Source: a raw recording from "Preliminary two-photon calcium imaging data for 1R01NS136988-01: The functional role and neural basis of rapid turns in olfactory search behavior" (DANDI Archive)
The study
In the fly's central complex, GLNO neurons relay self-motion information through the paired noduli to the EPG compass neurons, which track heading. The authors image left and right GLNO neurons in tethered flying Drosophila during mechanical or visual stimulation simulating rotation at different speeds, to ask how mechanosensation contributes to estimating self-rotation during rapid flight turns (saccades).

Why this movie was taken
It is one of many such sessions, here with mechanosensory stimulation of one 3-day-old female (sub-12; UAS-GCaMP7f;UAS-tdTomato x Gal4-R76E11). The two noduli lie one above the other; which is the fly's left is not stated. Left panel: GCaMP7f, brighter with calcium. Right panel: tdTomato, an activity-independent reference, same field. Channels were identified from their dynamics because the file's labels appear swapped. Each frame averages 6 raw frames (15.7 per s), so frames are about 0.38 s apart and faster changes are blurred; the 59.67 s clip is an excerpt of a longer recording. Background is subtracted, with light smoothing and a separate fixed contrast per panel; motion and bleaching are not corrected. Stimulus times, wing movements and scale are not given, and the picture may be rotated or mirrored.

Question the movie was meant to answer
Does calcium in the GLNO neurons of each nodulus change during the session, when, and how do the two sides compare, judged against the tdTomato reference?

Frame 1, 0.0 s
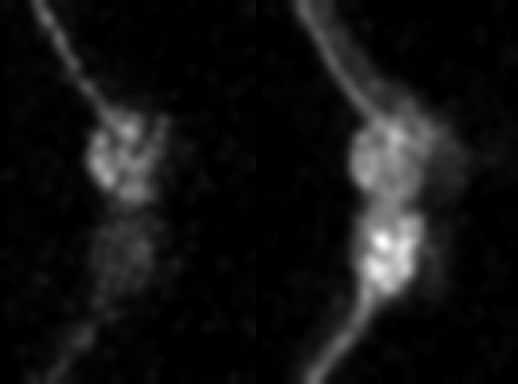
GLNO neurons carry signals from the lateral accessory lobe and gall into the paired noduli, where a separate neurite enters each nodulus and breaks into the terminal arbor seen here. In other work, GLNO cells contact PEN neurons in the noduli. When the fly rotates, a left-right imbalance in this pathway is thought to drive the two PEN populations unequally and so shift the EPG heading signal. The experiment asks whether mechanosensory cues for turning alter GLNO calcium, and whether they do so in opposite directions on the two sides.

The two sides start out unequal. In the upper nodulus, GCaMP7f is bright in lobed clumps, probably clusters of terminal varicosities, and continues along the incoming neurite; the lower arbor and its neurite are only faintly visible. tdTomato shows the reverse, with the lower arbor brightest, so thin labelling or loss of focus cannot easily explain its weak GCaMP7f signal. The upper GLNO terminals therefore probably hold more calcium and are more active, the lower ones being near rest. One frame cannot exclude a fixed difference in the ratio of the two proteins between sides; changes over time will test that. Whether a stimulus is already on is unknown.

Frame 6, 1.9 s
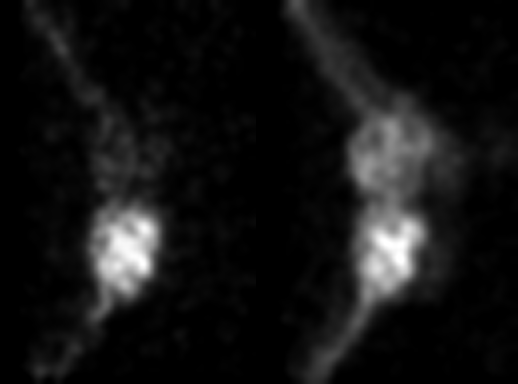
The GLNO pair reverses its left-right balance within two seconds. Calcium in the upper terminals begins to fall by about 0.8 s and is close to the dim level by 1.5 s, with GCaMP7f in their incoming neurite fading too. The lower arbor stays faint until about 1.1 s, rises modestly, then jumps between 1.5 and 1.9 s to exceed the upper side's starting brightness. Its neurite also brightens next to the nodulus. tdTomato changes far less in both arbors, so the small shift in focus seen along the neurites cannot explain the swap; this also rules out the fixed expression difference considered earlier as the sole cause.

The upper decline starts before the strong lower rise, so a burst in the lower cells probably did not trigger it. Shared turning input of opposite sign, withdrawing drive from one side and then exciting the other, fits better. The gradual fall probably includes calcium clearance and sensor decay. Whether a stimulus reversal or the fly's own turn caused this is unknown.

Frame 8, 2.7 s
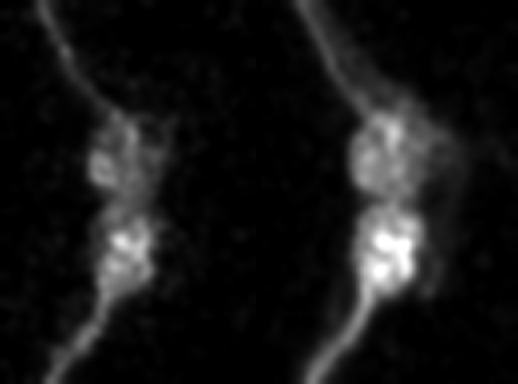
The lower GLNO terminals end their burst and the upper ones start to recover, so the left-right imbalance narrows, though the lower side still leads. Calcium in the lower arbor stays high through 2.3 s, then drops sharply by 2.7 s. tdTomato there brightens slightly over the same step, so the fall is not caused by focus or movement. The upper arbor gains a little GCaMP7f at 2.3 s and more by 2.7 s, most clearly in one lobe at its margin and in a strand below the neurite's entry. Its tdTomato also sharpens, so improved focus may account for part of this smaller rise. The same caveat applies to both neurites, which look brighter in both markers.

Opposite changes in the two arbors again fit paired turning input of opposite sign, now relaxing or reversing. The lower burst was therefore brief, about a second, probably with some sensor decay included. The patchy upper recovery could reflect varicosities with unequal calcium entry or just those in the focal plane.

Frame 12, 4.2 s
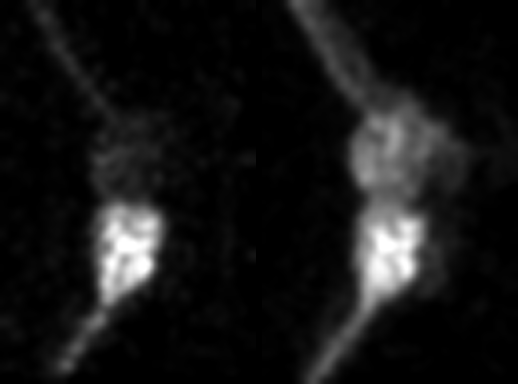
The GLNO pair passes briefly through balance, then swings hard back to the lower side. The lower terminals keep losing calcium until about 3.4 s, when the two arbors are nearly equal and the upper slightly ahead. Between 3.4 and 3.8 s lower GCaMP7f jumps across the whole arbor while the upper signal falls; by 4.2 s the lower is brighter still and the upper close to its dim level. tdTomato changes little in either arbor, so these are opposite calcium changes.

This time the two changes begin within the same frame step, so the upper side's earlier lead is not a fixed sequence. Repeated opposition favours a shared turn-related signal that excites one side while withdrawing drive from, or inhibiting, the other; inhibition between sides remains possible. The lower neurite does not brighten with the first jump of its arbor and gains only a little, relative to its tdTomato, by 4.2 s. Calcium therefore rises first and most at the terminals, and the neurite appears to follow late. The trigger is unknown.

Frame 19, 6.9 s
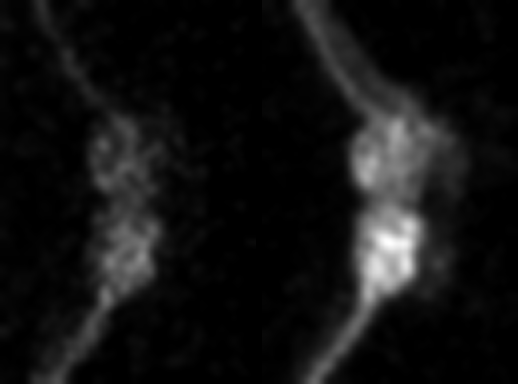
The lower GLNO terminals relax slowly, fire a second, smaller burst, then release the upper side. Their calcium declines stepwise from 4.2 to 5.4 s, yet the upper arbor stays dim, so loss of activity on one side is not enough to raise the other. By 6.1 s lower GCaMP7f has rebounded while the upper reaches its faintest. The lower arbor then fades slightly by 6.5 s and steeply by 6.9 s as the upper partly recovers, leaving the lower only modestly ahead. tdTomato stays comparatively steady in the lower arbor, so its fall, rebound and second fall are calcium changes. The upper arbor sharpens a little in tdTomato at 6.9 s, so focus may add to its recovery.

The steep final drop shows that sensor decay alone did not set the slower first decline; excitation to the lower side probably waned gradually, with suppression of the upper side, or lack of drive to it, persisting. The rebound suggests renewed turn-related input in the same direction, its source unknown.

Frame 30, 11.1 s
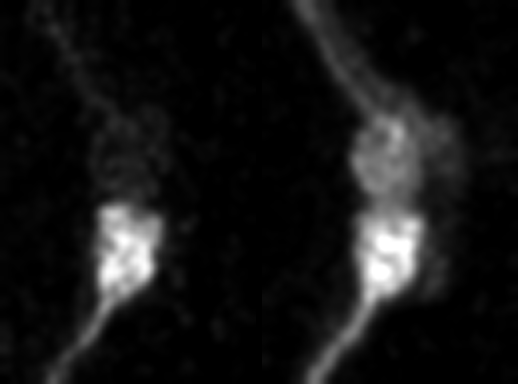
The GLNO pair makes two short swings, one to each side, then commits strongly to the lower side. Both arbors dim together by 7.6 s, so the two sides are not locked in strict opposition: shared drive can probably fall while their difference stays small. The lower terminals then gain calcium moderately by 8.4 s. In the next frame step they lose it, while the upper arbor more than doubles its GCaMP7f to take a clear lead at 8.8 s. That lead decays over about 1.5 s to two similarly low arbors by 10.3 s.

Lower GCaMP7f then surges across the whole arbor in one step, by 10.7 s, as the upper falls to a barely visible level at 11.1 s. The small tdTomato changes cannot account for either swing. The lower neurite brightens too, mostly after its arbor and with little tdTomato change. It did so late after the burst near 4 s as well, so strong bursts probably raise calcium beyond the terminals, with a delay.

Graded swings suggest that GLNO calcium could encode the strength as well as the direction of turn-related input. Without stimulus or wing records, varying turn speed or the fly's own motor state remain guesses.

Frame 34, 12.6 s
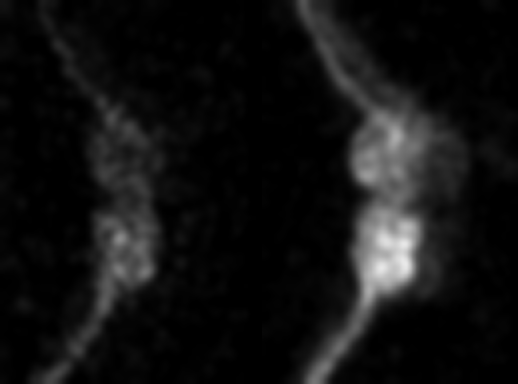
The lower GLNO terminals lose most of their burst over 1.5 s, and the upper ones recover only at the end, so the imbalance narrows without reversing. Lower GCaMP7f falls modestly through 11.9 s, then faster to a low, patchy level by 12.6 s. tdTomato there dims only slightly, so most of the loss is a fall in calcium. The slow start suggests that turn-related excitation wanes rather than stopping abruptly, with sensor decay contributing to the fall.

The upper arbor stays near its floor until 12.2 s and gains a little by 12.6 s, together with its neurite. Sharper tdTomato structure there means focus may account for part of this gain. As after the burst near 4 s, falling calcium on one side does not immediately raise the other. Inhibition that outlasts the peak, or simply absent drive to the upper side, could explain the lag.

The lower neurite near its entry fades less than the arbor, probably because calcium clears more slowly there, though focus may contribute.

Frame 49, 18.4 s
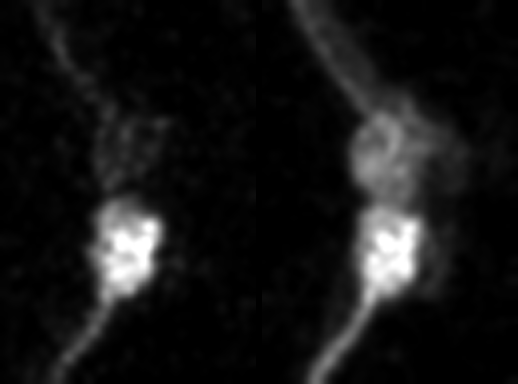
The GLNO pair swings fully in both directions: a lower burst, a clear but very brief upper lead, then two lower bursts, the second the strongest yet. The arbors sit near balance from 13.0 to 13.8 s, but by 14.5 s the lower terminals are flooded with calcium and the upper ones dim, a state still present at 15.3 s. At 16.4 s the upper arbor has its clearest lead since the opening and the lower is low and patchy. One frame step later, at 16.8 s, lower calcium has more than doubled and leads again, while the upper arbor is still partly active. The lower then eases by 17.6 s without losing its lead in raw signal, and surges by 18.4 s to its highest level so far. tdTomato changes far less than GCaMP7f in either arbor, so these are calcium swings.

The renewed upper rise shows that its cells can still be driven strongly, so bleaching or damage does not explain their dim phases. An upper phase lasting under a second fits a quick, turn-like event, from the stimulus or the fly's own turning attempts, rather than slow drift. Lower peaks look larger, but stronger labelling there, suggested by brighter tdTomato, could exaggerate the difference.

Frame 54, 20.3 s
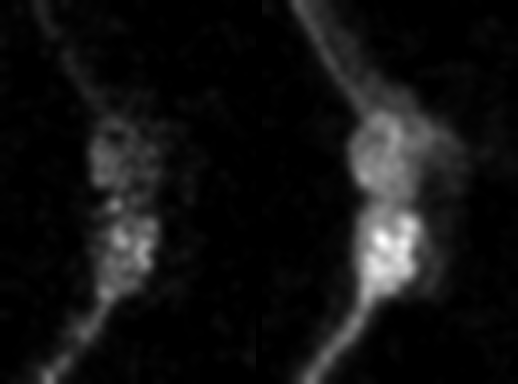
The lower GLNO terminals sustain their burst for most of a second and then shut down, and the upper side begins to recover only at the end. Lower calcium stays near its peak through 19.1 s, although display saturation could hide small changes there. It then falls in growing steps to a low, patchy level by 20.3 s, still slightly ahead of the upper arbor. tdTomato in the lower arbor dims only a little, so most of this is calcium loss.

The upper terminals stay near their floor until 19.9 s, then brighten by 20.3 s, mainly in one lobe, with little tdTomato change. This late release, also seen after earlier bursts, suggests that opposing drive must fall well below its peak before the upper side recovers, though inhibition remains a guess.

Neurite calcium lags on both sides: the upper neurite fades after its arbor has dimmed, and the lower stays visible as its arbor empties. Slower clearance there probably contributes, with some focus change possible.

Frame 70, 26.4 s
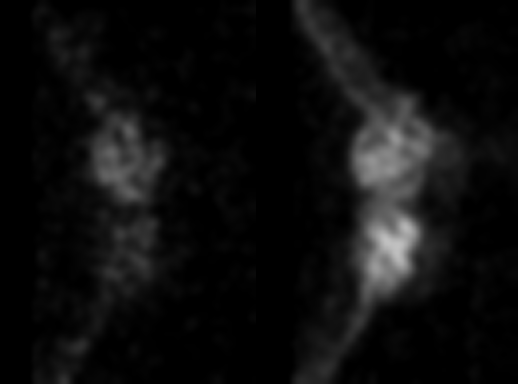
The GLNO pair lets the upper side reach a slight lead, abandons it within one frame step, holds a pulsing lower-side bias for about four seconds, then reverses. The upper arbor just passes the lower at 20.7 s; by 21.0 s the lower terminals have refilled with calcium and the upper ones are dim again. Lower GCaMP7f drops to an intermediate level at 22.2 s, surges again by 22.6 s and, after a smaller bump near 24.1 s, wanes through 25.2 s to a low level by 26.0 s. The upper arbor stays faint throughout, even in the trough, so opposing drive probably weakened there without changing sign. By 26.4 s the upper terminals lead clearly and the lower ones are near their floor.

Lower tdTomato changes little across both main peaks. At the reversal it drops by about a quarter, with both neurites dimming, so loss of focus accounts for much of the last lower decrease. The upper rise is real calcium, since tdTomato there does not increase. Two main pulses of same-direction turn input, from stimulus or fly, would fit.

The lower neurite's GCaMP7f fades at 24.5 s and returns at 25.2 s along with its tdTomato, so that dip is a focus change.

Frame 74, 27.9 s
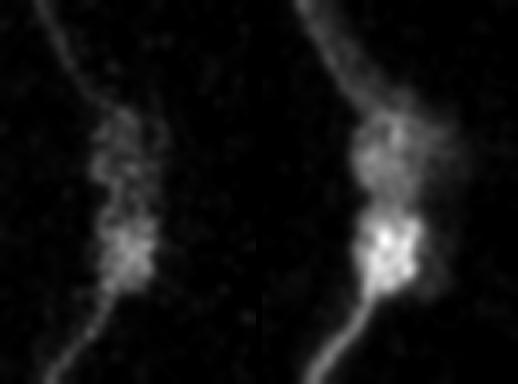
The GLNO pair completes its swing to the upper side with a brief burst, then hands the lead back to the lower side by a gradual crossover. Upper GCaMP7f jumps between 26.4 and 26.8 s with far less tdTomato change, while the lower terminals stay near their floor. By 27.2 s the upper arbor is fading and the lower rising; they are nearly equal at 27.5 s, and the lower leads moderately by 27.9 s.

tdTomato brightens in the lower arbor and its neurite as focus recovers, which exaggerates this return. The lower GCaMP7f gain, from near floor to a filled arbor, is nearly threefold and too large for focus alone. The overlap of two partly active sides suggests that turn-related input is reversing gradually, though lingering calcium and sensor decay in the upper terminals would look similar.

One lobe of the upper arbor is brightest from 26.8 to 27.5 s. It is also among the more densely labelled parts of that arbor in tdTomato, so its prominence may come partly from labelling and is weak evidence for unequal calcium handling among varicosities.

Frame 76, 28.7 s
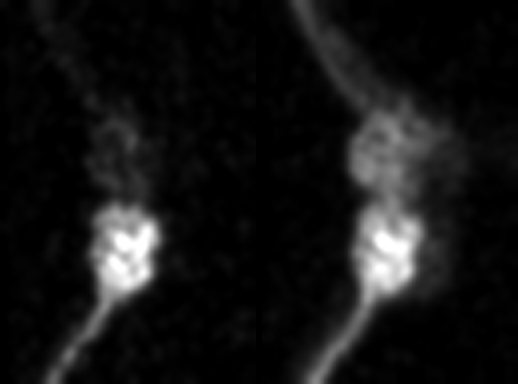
The GLNO pair turns its gradual crossover into a full commitment to the lower side. Lower GCaMP7f, only moderate at 27.9 s, jumps across the arbor by 28.3 s and fills it further by 28.7 s, where display saturation may hide the true peak. The upper terminals lose calcium in parallel, ending close to their floor. tdTomato in the lower arbor stays about as bright, and in the upper arbor it sharpens rather than fades, so focus explains neither change. This strengthens the earlier reading that turn-related input was reversing: a slow handover, then a steep rise in lower-side drive as the upper side is suppressed or loses its own drive.

The lower neurite also gains GCaMP7f with little tdTomato change, so calcium probably rises beyond the terminals, as near 11 s. The brightest clumps in the lower arbor largely match tdTomato-rich spots, so they probably mark densely labelled varicosities rather than local calcium hotspots. The trigger remains unknown.

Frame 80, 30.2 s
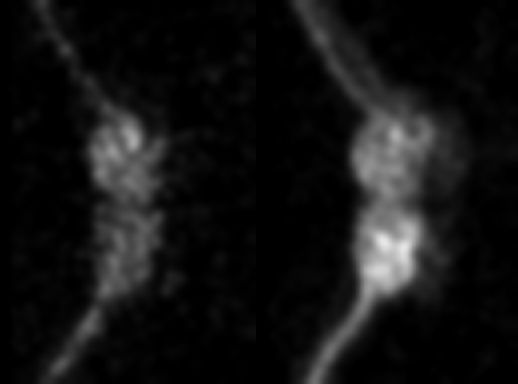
The lower GLNO terminals lose their burst in a slow, then fast decline, and the upper ones take a modest lead in one late step. Lower GCaMP7f wanes through 29.5 s, drops to an intermediate level by 29.8 s and is low by 30.2 s. The upper arbor stays near its floor until 29.8 s, then fills within about 0.4 s as its neurite brightens. tdTomato dims slightly in the lower arbor and gains a little in the upper, each following its own GCaMP7f. That pattern fits slight leak of GCaMP7f light into the reference better than focus, and it is far too small to produce the swap.

The late release repeats that of earlier bursts, but here the upper side overtakes. Turn-related input has probably weakened past balance and begun to favour that side, possibly with release from inhibition.

The bright clumps seen in the lower arbor at 28.7 s fade together with the rest of it, and what remains still largely follows the tdTomato pattern. Calcium therefore seems to fall across all its varicosities rather than in a few hotspots.

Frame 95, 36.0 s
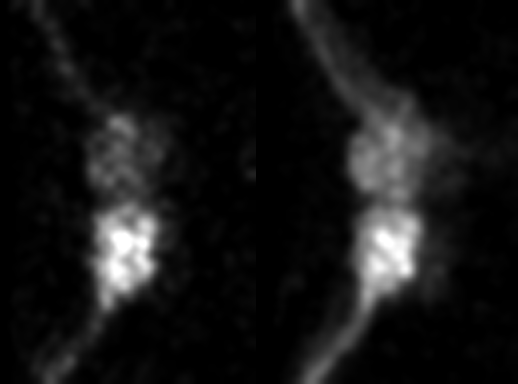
The GLNO pair strengthens its upper-side lead, settles into a quiet balance for two to three seconds, then swings to each side in turn. Upper terminals lead clearly at 31.4 s, with the lower near their floor. At 32.1 s a small lower rise brings the two level, and both sink to low, nearly equal calcium through 34.8 s. The upper side leads again at 35.2 and 35.6 s, before lower GCaMP7f surges in one step by 36.0 s and the upper falls. Lower tdTomato dims at 35.2 s and recovers at 36.0 s, so focus exaggerates that surge, but the GCaMP7f change is far larger.

The sustained low balance suggests weak turn-related input and argues against a strict flip-flop between mutually inhibiting sides. Lower calcium is dimmer at 31.4 s than in the following balance despite similar tdTomato, so a turn signal probably also pushes the opposed side below its resting level.

The brightest upper lobe lies near the neurite's entry at 30.2 s but in the densely labelled flank at 31.4 and 35.2 s. Shifting input or focal plane could explain this, on top of uneven labelling.

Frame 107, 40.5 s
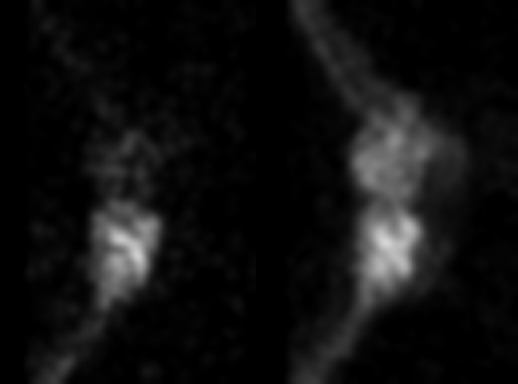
The GLNO pair holds its lower-side bias for more than four seconds without reversing, one of the longest such phases so far, but the strength of that bias rises and falls. The lower terminals stay near their calcium peak through 37.9 s and step down at 38.3 s while their tdTomato stays bright. They refill close to peak at 39.0 s, ease again, refill a second time at 40.2 s, and are at an intermediate level at 40.5 s. Lower tdTomato is little changed across both refills, so they are calcium rises, although it weakens at 40.5 s, when focus adds to the dimness. Repeated refilling within one bias suggests turn-related input arriving in pulses of the same direction, from stimulus or fly. Simple adaptation to a constant input would not restore the signal.

The upper arbor takes until 37.5 s to empty although the lower is already strong at 36.0 s, so slow calcium clearance and sensor decay probably contribute. It then stays near its floor despite steady tdTomato, even in the lower side's troughs, showing that a reduced lower-side bias can coincide with nearly complete silence on the upper side. The upper neurite again outlasts its arbor, modestly supporting slower clearance there.

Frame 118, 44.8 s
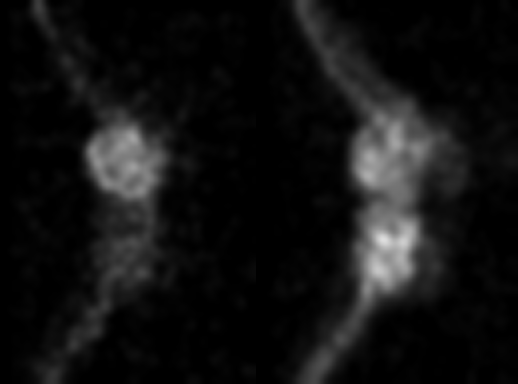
The lower GLNO terminals end their sustained bias, refill in a graded burst, then yield abruptly to the upper side. Lower GCaMP7f collapses by 41.3 s although tdTomato there brightens, so this is real calcium loss, leaving two low, nearly equal arbors at 41.7 s. The lower side then builds through 42.1 s to a high level by 42.5 s that holds beyond 43.2 s, while the weak upper signal sinks to its floor. This paired, graded change fits turn-related input that fell close to zero and returned in the same direction. The strong rebound shows that the cells were not exhausted.

The lower arbor is only slightly past its peak at 44.0 s, yet by 44.8 s the upper leads clearly and the lower is nearly empty. Lower tdTomato dims by more than a fifth, so some focus loss exaggerates the lower fall, but the GCaMP7f loss is much larger. The upper tdTomato gain is small and no more than GCaMP7f light leaking into the reference would give, so the upper rise is calcium. Such a fast handover suggests that the input itself reversed sign, probably with active suppression of the lower side; stimulus or fly as its source remains unknown.

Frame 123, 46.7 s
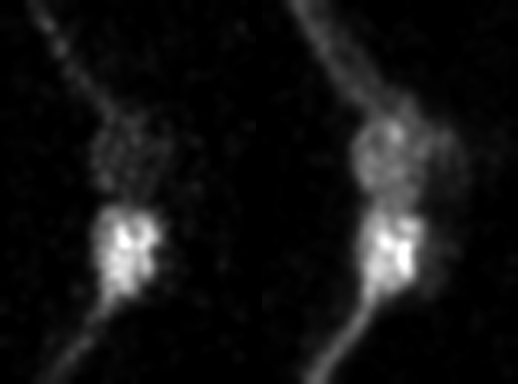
The GLNO pair holds its upper-side lead for about a second, lets it wane, then hands over steeply to the lower side. Upper calcium peaks near 45.1 s and declines through 45.9 s while the lower terminals stay near their floor. Lower GCaMP7f then reaches rough balance at 46.3 s and surges by 46.7 s, as the upper arbor nearly empties. tdTomato brightens in the lower arbor and dims in the upper, each along with its own GCaMP7f. Leak of GCaMP7f light into the reference accounts for most of this, so the swap itself is calcium.

This mirrors the late release after lower bursts: here too, one side fades before the other responds. The lag is therefore not peculiar to the upper cells, and fits a shared turn-related input that weakens before reversing sign. Inhibition that outlasts the upper peak remains possible, and some of the slow fade is probably sensor decay. Whether the stimulus or the fly drove the reversal is unknown.

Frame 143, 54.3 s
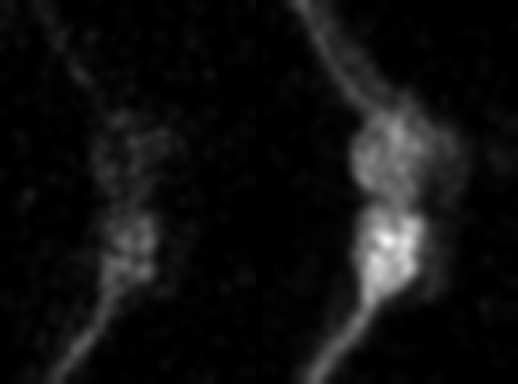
The GLNO pair keeps favouring the lower side for most of seven seconds, but in pulses and with one near-balance in the middle, and it ends in a collapse without visibly handing over to the upper side. Lower calcium dips at 48.2 s and refills at 48.6 s, then wavers between high and intermediate through 50.5 s. At 50.9 s it drops to a low, patchy level while the upper arbor gains a modest signal that lasts to 51.3 s. By 51.6 s the lower has refilled and the upper is dim again. The lower is high once more at 53.2 s, and low at 54.3 s. Lower tdTomato changes only slightly around the 50.9 s trough and at the final collapse, so both are mostly calcium loss. The refilling argues against simple adaptation to constant input; pulses of turn-related drive in the same direction, from stimulus or fly, fit better.

The upper terminals stay near their floor from 49.0 to 50.5 s even as the lower ones waver, and respond only when lower calcium falls steeply. Opposing drive must therefore weaken well below its peak before the upper side recovers. At 54.3 s the lower still leads slightly, which suggests weak input rather than a reversal.

The lower neurite keeps its GCaMP7f as the arbor empties, with steady tdTomato, again supporting slower clearance there.

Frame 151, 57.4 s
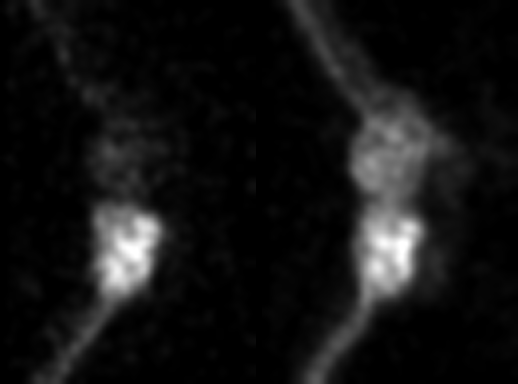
The GLNO pair lets the earlier collapse run into a slight upper-side lead, then returns to the lower side in uneven steps. Lower calcium keeps falling and the weak upper signal grows until 55.5 s, so the weak lower lead at 54.3 s was probably a point on a slow, weak reversal rather than a settled state. Lower GCaMP7f then jumps by 55.8 s while the upper arbor is still partly active. The upper dims by 56.2 s as the lower gains a little more; the lower dips briefly at 56.6 s, recovers by 57.0 s and surges by 57.4 s, with the upper low. Lower tdTomato changes far less than GCaMP7f, so these are calcium changes.

The stepped rise suggests that turn-related drive returned in the same direction as before and then strengthened, from stimulus or fly. The brief overlap could be sensor decay in the upper terminals, or suppression lagging behind excitation.

The lower neurite, still visible at 54.3 s, faded by 55.5 s, after its arbor had emptied, which again fits slower clearance.

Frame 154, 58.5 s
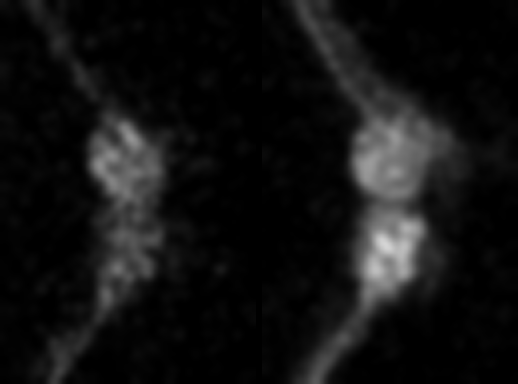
The GLNO pair ends the lower-side burst and tips modestly toward the upper side. Lower calcium falls from its 57.4 s peak in growing steps through 58.1 s, then drops to a low, patchy level by 58.5 s. The upper terminals stay near their floor until 58.1 s, gaining a trace at most, then fill across the arbor within that last step, and their neurite brightens slightly. Lower tdTomato dims, so a little focus loss may exaggerate the lower fall. Upper tdTomato gains only what GCaMP7f light leaking into the reference would give, so the upper rise is calcium.

This closely repeats the handover near 30 s. Turn-related input probably wanes and then changes sign, with the steep lower loss and upper gain sharing one step. Release of the upper side from inhibition would look much the same. The lower terminals still hold some calcium, probably because clearance and sensor decay are incomplete. Whether the stimulus or the fly's own turn reversed remains unknown.

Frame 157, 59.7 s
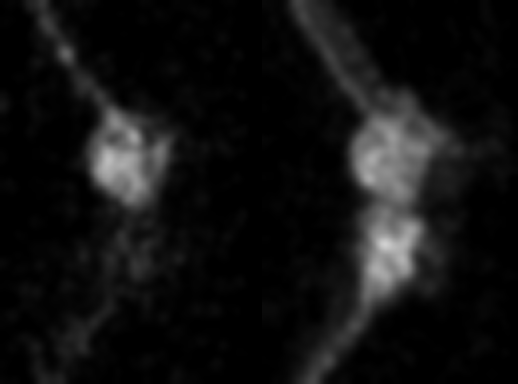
The GLNO pair turns its modest upper-side lead into a strong one, which still holds when the clip ends. Upper GCaMP7f rises in shrinking steps from 58.5 s and levels off by 59.3 to 59.7 s. The lower terminals drain steadily to near their floor, so the calcium left there at 58.5 s was probably still clearing. tdTomato changes little in either arbor over this last second, so these are opposite calcium changes.

The continued divergence favours turn-related input that truly reversed sign, rather than a mere return to rest; release from inhibition could still contribute to the upper rise.

The upper neurite is brightest at 59.7 s, after its arbor has filled, without a matching tdTomato gain. Calcium probably builds more slowly there, complementing its slow clearance.

Over the minute, the two sides mostly alternate, with graded strength and occasional balance. Without stimulus or wing records, this opposition cannot be assigned to mechanosensation or to the fly's own turning.

